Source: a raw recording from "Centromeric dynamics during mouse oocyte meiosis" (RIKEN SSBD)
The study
Confocal time-lapses of mouse oocytes in meiosis, on SUMO, PIAS ligases, Sgo2 and PP2A at centromeres, and on centromeric cohesion.

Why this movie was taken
It is one of a set of oocytes expressing dominant-negative PIAS tethered to kinetochores through CENP-C. Here the linker is, by its name, a cleavable Rec8 fragment (Rec8f); other oocytes carry a non-cleavable one (Rec8f(nc)), apparently for comparison. Rec8 is a meiotic cohesin subunit that separase can cut. Left: fluorescence, green mNeonGreen on the fusion, magenta H2B-mCherry (chromosomes), maximum projection of 10 planes 2.6 µm apart. Right: transmitted light, middle plane only. Field 30 µm, 0.119 µm per pixel; 161 frames, about 5.86 min apart, 0 to 937.1 min. The stage at the first frame is not recorded. Whole-field jumps are probably microscope re-centring. Contrast is fixed per channel for this movie alone, so weak green may be mostly background; bleaching is uncorrected; 7 frames are missing and black. The raw recording was not chosen for what it shows and may be uneventful.

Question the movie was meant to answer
How do the chromosomes and the tethered fusion signal behave over time in an oocyte carrying the cleavable linker?

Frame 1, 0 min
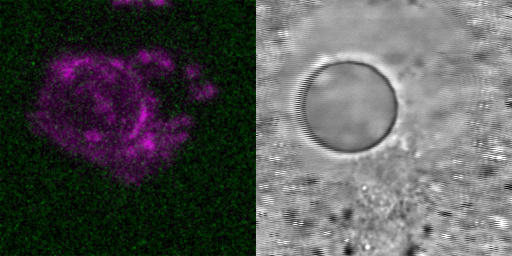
The oocyte is still in prophase I arrest, with its nucleus, the germinal vesicle, intact. Transmitted light shows a smooth, spherical nucleolus about 11 µm across, lying in clear nucleoplasm beside granular cytoplasm. H2B-mCherry shows decondensed chromatin: part of it hugs the nucleolus as a curved rim, and the rest forms clumps and diffuse patches through the nucleoplasm. No separate bivalents are visible yet.

In mouse oocytes generally, Cdk1 activation ends this arrest. The nuclear envelope breaks down, chromosomes condense into 20 bivalents and a spindle assembles. Rec8 cohesin holds each bivalent together until separase cuts it along the arms at anaphase I. Sgo2 and PP2A protect centromeric Rec8 by keeping it dephosphorylated, so sister chromatids stay paired until meiosis II.

The experiment uses CENP-C to hold dominant-negative PIAS at kinetochores, probably to perturb local SUMOylation. The Rec8 fragment should let separase cut the tether. In the construct's name, mNeonGreen and PIAS lie on one side of that fragment and CENP-C on the other, so a cut should release mNeonGreen from kinetochores, if the name gives the true order.

The fusion forms no clear kinetochore foci now, only a faint, even signal like background. It may be too scarce to detect, or not yet concentrated at centromeres.

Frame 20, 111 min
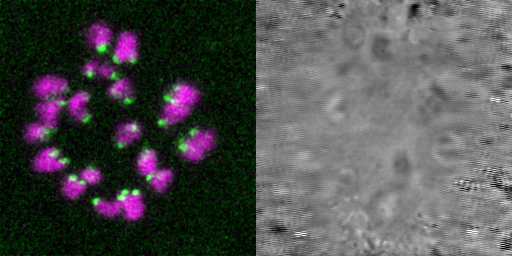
The oocyte has resumed meiosis and reached early prometaphase I. Between 29 and 35 min the nucleolus and the outline of the germinal vesicle vanish, so the envelope has probably broken down, and chromatin draws into a compact clump. From 59 min the clump resolves into stubby bivalents, which by 111 min have spread into a loose ring about 23 µm across. Most fusion foci face inward. In mouse oocytes generally, a growing ball of microtubules pushes chromosomes outward while kinetochores engage it; that probably explains this layout, though microtubules are unlabelled.

The fusion first forms clear foci at 41 min, at most 12 min after the last view of the intact vesicle, and many are bright by 53 min, so it does reach kinetochores. Its arrival after apparent envelope breakdown could reflect cytoplasmic fusion gaining access, continued synthesis, or stronger binding as Cdk1 activity rises. Several bivalents carry foci at opposite ends, as expected for homologous kinetochores still linked by chiasmata. Foci persist at 111 min, as expected with separase still inhibited.

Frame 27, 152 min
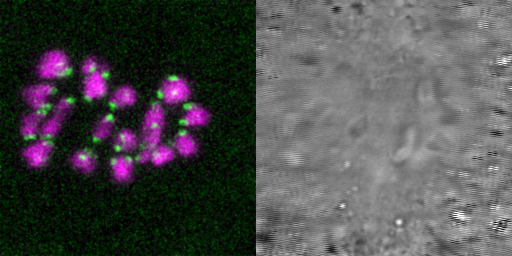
The bivalents are still in prometaphase I, but their ring is giving way to a flatter band, probably as the spindle begins to organise along one axis. Through 129 min individual bivalents turn and shift while the ring stays about 22 µm across. Most of the flattening comes between 141 and 152 min, when one dimension falls to about 16 µm and the other hardly changes. In mouse oocytes generally, chromosomes form a belt around the young spindle before it becomes bipolar. A belt tilting toward side view could flatten the same way in projection, so real compaction is not proven.

Several bivalents now hold paired foci at opposite ends, roughly along the band's short axis, and a few look stretched. Early opposing pull on homologous kinetochores would explain this, though orientations remain mixed and overlapping bivalents can mimic stretching.

The fusion stays in discrete kinetochore foci with no clear loss, giving no sign of tether cleavage, and no homologues have visibly separated.

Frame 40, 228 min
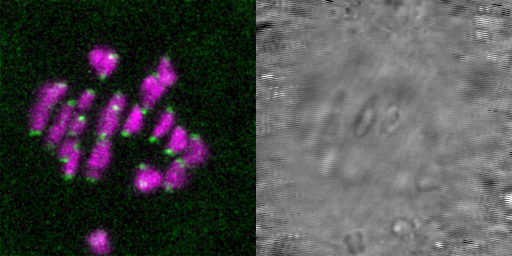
The spindle is now pulling homologous kinetochores toward opposite poles, so many bivalents are bi-orienting in late prometaphase I. From 176 min a growing group lies parallel, and by 228 min several are rods up to about 6 µm long with fusion foci at both ends. The shared direction implies a mostly bipolar spindle, its axis running along the rods. It also supports opposing pull over simple overlap as the cause of the stretching noted earlier.

Congression is not steady. Measured along the rods, the band is shortest at 199-205 min, about 12-14 µm, then loosens to about 24 µm by 228 min, with bivalents off it on both sides. One body, first visible off the band at 217 min, is about 7 µm away toward a probable pole by 228 min. These may be mono-oriented bivalents awaiting error correction, common at this stage in mouse oocytes. The farthest body's foci at 228 min are too faint to show its attachment, or exclude a separated homologue.

Foci persist, some dimmer, which bleaching or depth could explain. With no collective homologue separation, nothing indicates separase cleavage.

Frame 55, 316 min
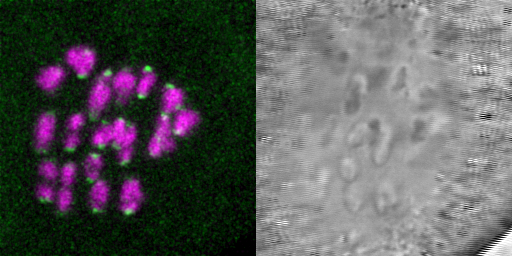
The oocyte stays in prometaphase I: most bivalents are bi-oriented, but they do not hold a stable metaphase plate. By 258 min most are parallel rods with fusion foci at both ends, in two staggered tiers. These tiers are not separating homologues, because individual rods in both still carry foci at each end.

The isolated body noted at 228 min shows two foci by 234 min and rejoins the group between 275 and 281 min, so it was probably an intact bivalent congressing late, not a lost homologue. Another stays off the opposite side throughout. The group tightens near 287 min, then scatters again, spanning roughly 20 µm along the probable spindle axis by 316 min. Unstable attachments or uneven forces along the spindle could explain this. Tethered dominant-negative PIAS might contribute, but this movie has no control.

Foci persist without collective homologue separation, so separase has probably not been activated. The oocyte edge now enters the field, as expected if the spindle is nearing the cortex, though re-centring leaves this uncertain.

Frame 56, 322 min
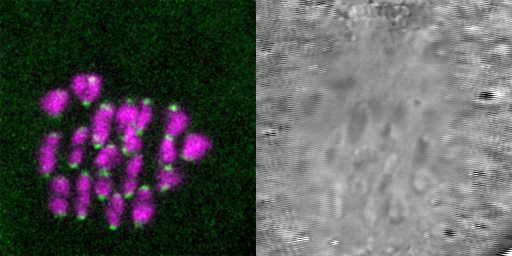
The bivalents remain in prometaphase I, still under bipolar tension, and over these six minutes they line up more neatly without forming a plate. The crowded central group opens into distinct rods lying along the probable spindle axis, many with fusion foci at opposite ends. Several are stacked end to end along that axis, so chromosomes are oriented correctly but not centred. About 19 bodies can be distinguished, close to the 20 expected for intact bivalents once overlap is allowed for.

The group shortens from about 20 to 18 µm as the two outlying bodies move nearer the rest. One of them again shows a second focus opposite its inward-facing one, as it did at 310 min, so it is probably an intact bivalent. This small move fits earlier back-and-forth swings, probably from kinetochores adjusting their microtubule attachments, and need not be lasting congression.

One bivalent at the far side has a narrow gap between its halves, but the halves do not move further apart, so chiasmata probably still link them. The persistent foci give no sign of separase cleavage.

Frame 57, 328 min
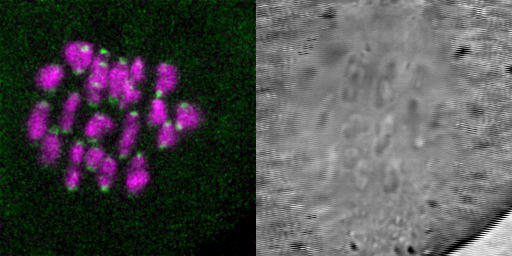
The bivalents are still in prometaphase I, and individual ones slide and flex along the probable spindle axis without net congression. The group keeps its length of about 18 µm. After discounting a shift shared with the oocyte edge, several rods move about 1 µm toward the two outlying bivalents, which therefore stand out less because the group approaches them. Uneven pulling or pushing by microtubules would explain such small, independent moves.

Homologues remain linked. Two bivalents that had narrow gaps between their halves now look continuous, while a neighbouring rod has become narrow-waisted. Tension that rises and falls on intact chiasmata probably explains this, although tilting could also open or close a gap in projection. Either way, it supports the earlier reading that such gaps are not anaphase separation.

The fusion persists at kinetochores, often at opposite ends of a rod. Some foci dim and others brighten, probably through depth and orientation, giving no sign of collective cleavage by separase.

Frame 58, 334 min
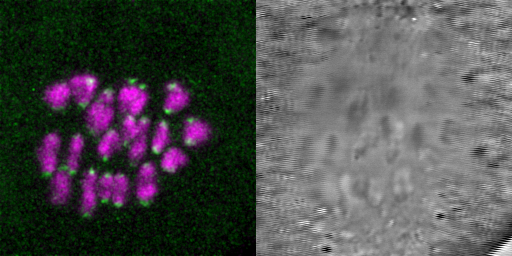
The bivalents stay in prometaphase I, sliding past one another without net congression: along the rods the group still spans about 17-18 µm, as it did six minutes earlier. Four rods at one side now lie nearly abreast, with fusion foci at similar levels, so their kinetochores probably feel similar forces. Other bivalents remain stacked in front of them, so this is not yet a metaphase plate. The two outlying bivalents also stay at the group's opposite edge. Local ordering without shortening suggests that neighbouring bivalents share a balance of forces while the group as a whole is not gathered to the equator.

Homologues are still joined: the bivalent with the clearest gap between its halves at 328 min now looks continuous, about 5 µm long, with foci at both ends. This again suggests fluctuating tension or tilt across intact chiasmata. The fusion persists at kinetochores, so the tether shows no sign of separase cleavage.

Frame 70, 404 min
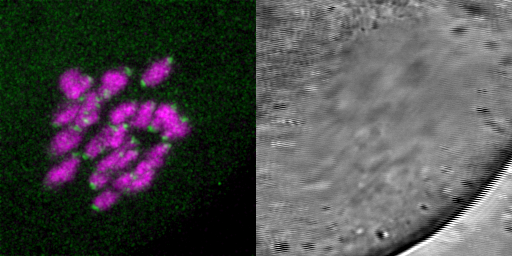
The spindle turns within the oocyte and comes nearer the cortex, but the bivalents remain in prometaphase I. Until 369 min the rods keep their former direction; by 381 min they have swung roughly 20°, and by 404 min about 35°. The granule-free spindle zone tilts with them, so the whole spindle has probably rotated, unless the oocyte itself rolled. Its axis now lies nearly parallel to the nearest cortex. The nearest chromosomes are roughly 5 µm closer to the oocyte edge, a distance re-centring cannot alter, though focus drift could. In mouse oocytes generally, actin moves the spindle cortically.

Bivalents still form staggered tiers spanning about 20 µm along the axis, without a plate. One far toward a probable pole carries foci at both ends, so it seems bi-oriented yet uncentred, pointing to unbalanced forces more than mono-orientation.

A gap between one bivalent's halves at 346-357 min is no longer evident by 369 min. Homologues stay joined and fusion foci persist. The foci fade slowly, by about a quarter since 334 min, with no sudden drop. Oocytes carrying the non-cleavable linker show similar slow fading before anaphase, so bleaching or turnover explains it better than separase cleavage.

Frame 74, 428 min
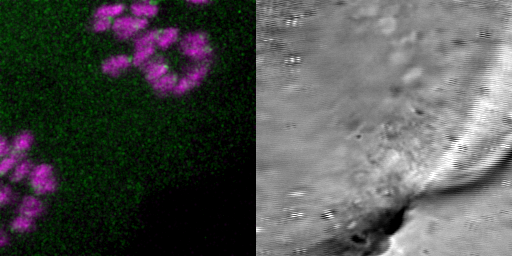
The oocyte enters anaphase I between 416 and 428 min, without having formed a tight metaphase plate. At 416 min most bivalents are still continuous rods. By 422 min they have become more numerous, shorter bodies, and by 428 min two sets lie more than 20 µm apart centre to centre, with a clear gap of about 11 µm along the former bivalent axis; one is partly outside the field. Separase has therefore probably been activated and cut arm Rec8, releasing the chiasmata. Rapid spindle elongation probably adds to the separation. Because bivalents were staggered, their homologues still intermingle at 422 min.

The cortex, smooth at 422 min, is notched by 428 min beside the midpoint between the sets. This is probably a one-sided cytokinetic furrow, induced by the midzone of a spindle still parallel to the cortex. In other mouse oocytes, spindles that are not perpendicular to the cortex also furrow early in anaphase (PMC6168559).

Fusion foci are distinct at 416 min but fewer by 428 min, with about 60% of the former contrast. Separase cleaving the Rec8f tether would explain this, but H2B also dims by about a quarter, so focus or motion may contribute.

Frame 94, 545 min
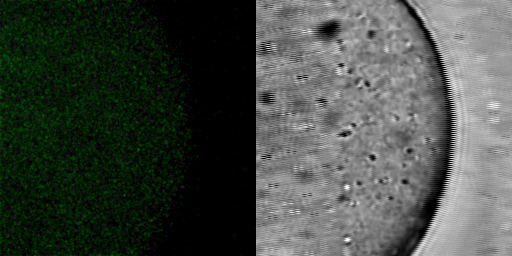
The oocyte continues through the end of anaphase I, but the microscope then loses its chromosomes. One separated set, all in view at 433 min, measures about 14 by 10 µm and packs to about 13 by 9 µm by 439 min; at 445-451 min its visible part is a dense mass, though the field edge now cuts it. The clustering suggests late anaphase or telophase I, and whether this set belongs to the oocyte or the polar body is unclear. A cleft deepens from 439 min and by 445-451 min is about 15 µm long, with granular cytoplasm on both sides at 445 min, so the furrow has probably ingressed between two lobes. Completed cytokinesis is not shown.

H2B-mCherry brightens as the chromosomes pack, yet fusion foci keep less than half their pre-anaphase contrast from 433 min onward. Focus alone therefore explains their loss less well, and separase cleavage gains some support. In three oocytes with the non-cleavable linker the foci kept roughly 55-90% at this stage, but so small a sample, with bleaching and crowding, cannot prove it. Some fusion persists.

From 457 min the field holds only chromosome-free granular cytoplasm beside smooth cortex, which probably reflects drift or mis-centring. The faint, even mNeonGreen signal says nothing about kinetochores, and meiosis II entry cannot be judged.

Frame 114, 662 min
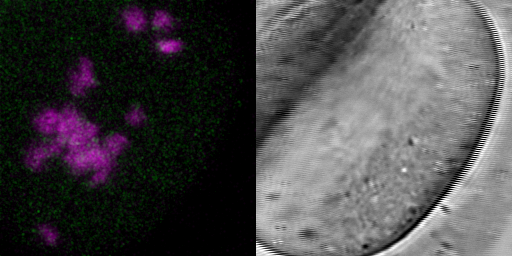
The furrow noted at 445 min persists: a second lobe comes into view beside the oocyte from about 592 min, and a sharp crease separates the two at 615-621 min, so cytokinesis has probably finished, although abscission is not shown. Chromosomes reappear at 615 min, in this second lobe. It is about 20 µm wide and over 30 µm long. It could be an unusually large polar body, as a spindle lying parallel to the cortex might produce, or the oocyte itself.

Whether these chromosomes are the set last seen at 451 min or its sister cannot be told. They are now separate condensed bodies, with no nucleus visible. A clump with outliers spans over 25 µm by 662 min, without a plate. In oocytes generally, homologue sets pass into meiosis II without interphase, so these are probably dyads in a disordered prometaphase II-like state, or scattered in a polar body with a failing spindle. A granule-free zone hints at a spindle.

Some bodies carry clear fusion foci at 621-644 min, fainter at 662 min. Their contrast is about that of the foci left at 445 min, so incomplete loss at anaphase is enough to explain them, and reloading once separase is inhibited again need not be invoked.

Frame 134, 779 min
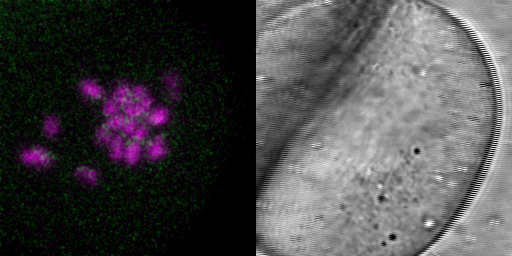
The chromosomes first order themselves like those on a bipolar meiosis II spindle, and the whole complex then turns inside its lobe. By 679-703 min most form a band lying across the clear zone, with stragglers on both sides up to about 28 µm apart, probably toward the two poles. This favours an active spindle over the passive scattering suggested at 662 min.

From about 697 min both sets of stragglers swing round the main group in the same direction, staying roughly opposite each other. The group's own long axis turns with them at first, while the crease between the lobes keeps its direction, so the spindle rather than the cell is probably rotating. By 779 min the stragglers have moved through about 160-200°, fastest between 720 and 750 min. In mid-turn the band rounds, stragglers draw closer, and at 738 min the group is a rosette of separate bodies. A spindle tilting toward the viewer as it turns would explain this without collapse, though it may also shorten. Actin-driven flow or microtubule contact with the cortex could drive the turn; neither is labelled.

About 16-20 bodies are distinguishable at 738 min, closer to 20 dyads than 40 separated chromatids, so centromeric cohesion probably persists. Weak fusion foci remain, many facing inward, as expected if kinetochores engage central microtubules while arms point outward. No anaphase II is visible.

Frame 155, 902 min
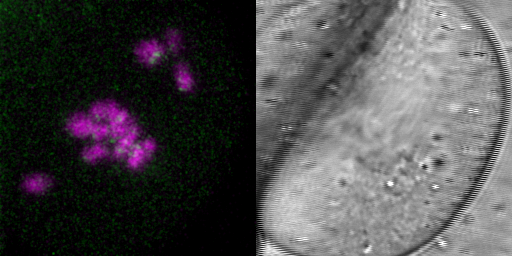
The spindle completes most of a full turn and stops, leaving the chromosomes in a bipolar, metaphase II-like arrangement that several still fail to join. The outlying bodies go on circling the main group until about 843-850 min, roughly another 110-130° since 779 min. They come to rest on opposite sides, three toward one probable pole and one toward the other, so the spindle axis again runs roughly along the crease between the lobes. This layout then changes little to 902 min. The main group, loose at 797 min, tightens into an oblique band by 879 min across the line joining the outliers, then loosens slightly to about 11-12 µm long. The cortex and crease may finally have trapped the spindle in the lobe's long direction, but this is a guess.

Two of the polar bodies can be followed outside the group from about 802 min, through the last part of the turn, so they probably move with the spindle. They may be mono-oriented dyads. Their fusion foci do not consistently face the nearer pole, however, so attachment is uncertain.

No collective separation is seen, consistent with a metaphase II-like arrest and largely retained centromeric cohesion, though single chromatids among the smaller outliers cannot be excluded. Weak fusion foci persist at some kinetochores, with no new sign of cleavage.

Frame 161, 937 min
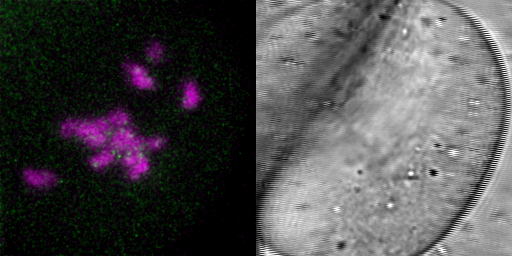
The chromosomes stay in a disordered metaphase II-like state to the end of the recording, with microtubules probably still moving individual dyads on and off the plate. The main group keeps its oblique orientation and the spindle no longer turns, but from 925 min the group loosens into more separate bodies with protruding ends.

Of the three outliers near one probable pole, one keeps fusion foci on its group-facing side through 925 min. It then turns, elongates and moves roughly 2 µm closer to the group by 937 min. Kinetochore attachment to microtubules from the opposite pole could explain this late congression. At 914-920 min its two foci lie side by side, as expected for paired sister kinetochores. The outlier on the other side stays out, so alignment remains incomplete.

No anaphase II occurs, consistent with metaphase II arrest and retained centromeric cohesion. Weak foci remain on several chromosomes, so some fusion is present after meiosis I. Oocytes with the non-cleavable linker also carry only weak foci this late, so the dimness alone does not show how far separase cut the tether.

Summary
The oocyte leaves prophase I arrest, losing its nucleolus and germinal vesicle outline between 29 and 35 min, and resolves bivalents from 59 min. The fusion appears at kinetochores by 41 min. An initially disordered chromosome ring flattens by about 152 min, and by 228 min spindle forces, inferred because microtubules are unlabelled, stretch many bivalents between opposite poles. They remain linked, presumably by chiasmata held by Rec8 cohesin, but shift along the spindle axis for hours without a stable plate (316, 334 min). Between 369 and 404 min the spindle probably rotates about 35°, to lie parallel to the nearest cortex. Homologues separate between 416 and 428 min, implying separase activation, and a furrow notches the cortex. Chromosomes are out of view from 457 to 609 min. From 615 min, condensed chromosomes occupy one lobe, without a visible nucleus. They form a band, and between about 697 and 850 min the whole complex turns through most of a circle, passing through a rosette, before settling as an incomplete metaphase II-like plate with outliers at 937 min. No anaphase II is seen.

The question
This movie answers partly. Chromosome behaviour is clear: bivalents bi-orient but align poorly (228-404 min), homologues separate at 416-428 min, and later chromosomes congress incompletely (662-937 min). The fusion stays at kinetochores throughout prometaphase I, fading slowly by about 40% from 111 to 404 min, as it also does in oocytes with the non-cleavable linker. As homologues separate, foci then drop to less than half their remaining contrast within about 20 min (416-433 min) and do not recover while H2B-mCherry brightens (445 min). If mNeonGreen lies on the PIAS side of the linker, as the construct's name implies, this fits separase cutting the tether. In sister recordings, foci after anaphase keep about 45% in another Rec8f oocyte and roughly 55-90% in three Rec8f(nc) oocytes, which supports cleavage modestly. Weak foci at 621-644 and 937 min show that loss is incomplete, but by then both constructs are weak. Bleaching, depth, few oocytes and the tracking gap prevent proof, and with no untethered control PIAS inhibition cannot be credited with these behaviours.

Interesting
1. Anaphase I begins although bivalents are still staggered along the spindle (416-428 min). The checkpoint responds weakly to a few misaligned chromosomes in mouse oocytes (PMC3898714), or the fusion may weaken it. The staggering is clear; its cause is not. Mad2 imaging, cold-stable microtubule staining and untethered controls would test this.

2. The division may be unusually symmetric. The spindle probably lies parallel to the cortex, furrowing begins very early in anaphase, and the chromosome-bearing lobe later exceeds 30 µm in length. Confidence is moderate, since the whole oocyte is never seen and lobe identity is unknown. Whole-oocyte imaging with tubulin and actin markers would measure both products and spindle position.

3. The meiosis II-like complex turns through roughly 280-330° within its lobe (697-850 min), yet outliers persist on both sides (to 937 min). Confidence is high for the turn and the scatter, low for the causes. One Rec8f(nc) oocyte also keeps late outliers and another Rec8f oocyte forms a tidy plate, so linker type does not obviously explain poor alignment. Tubulin and actin imaging would show what turns the spindle, and chromosome spreads would distinguish attachment faults from cohesion loss.

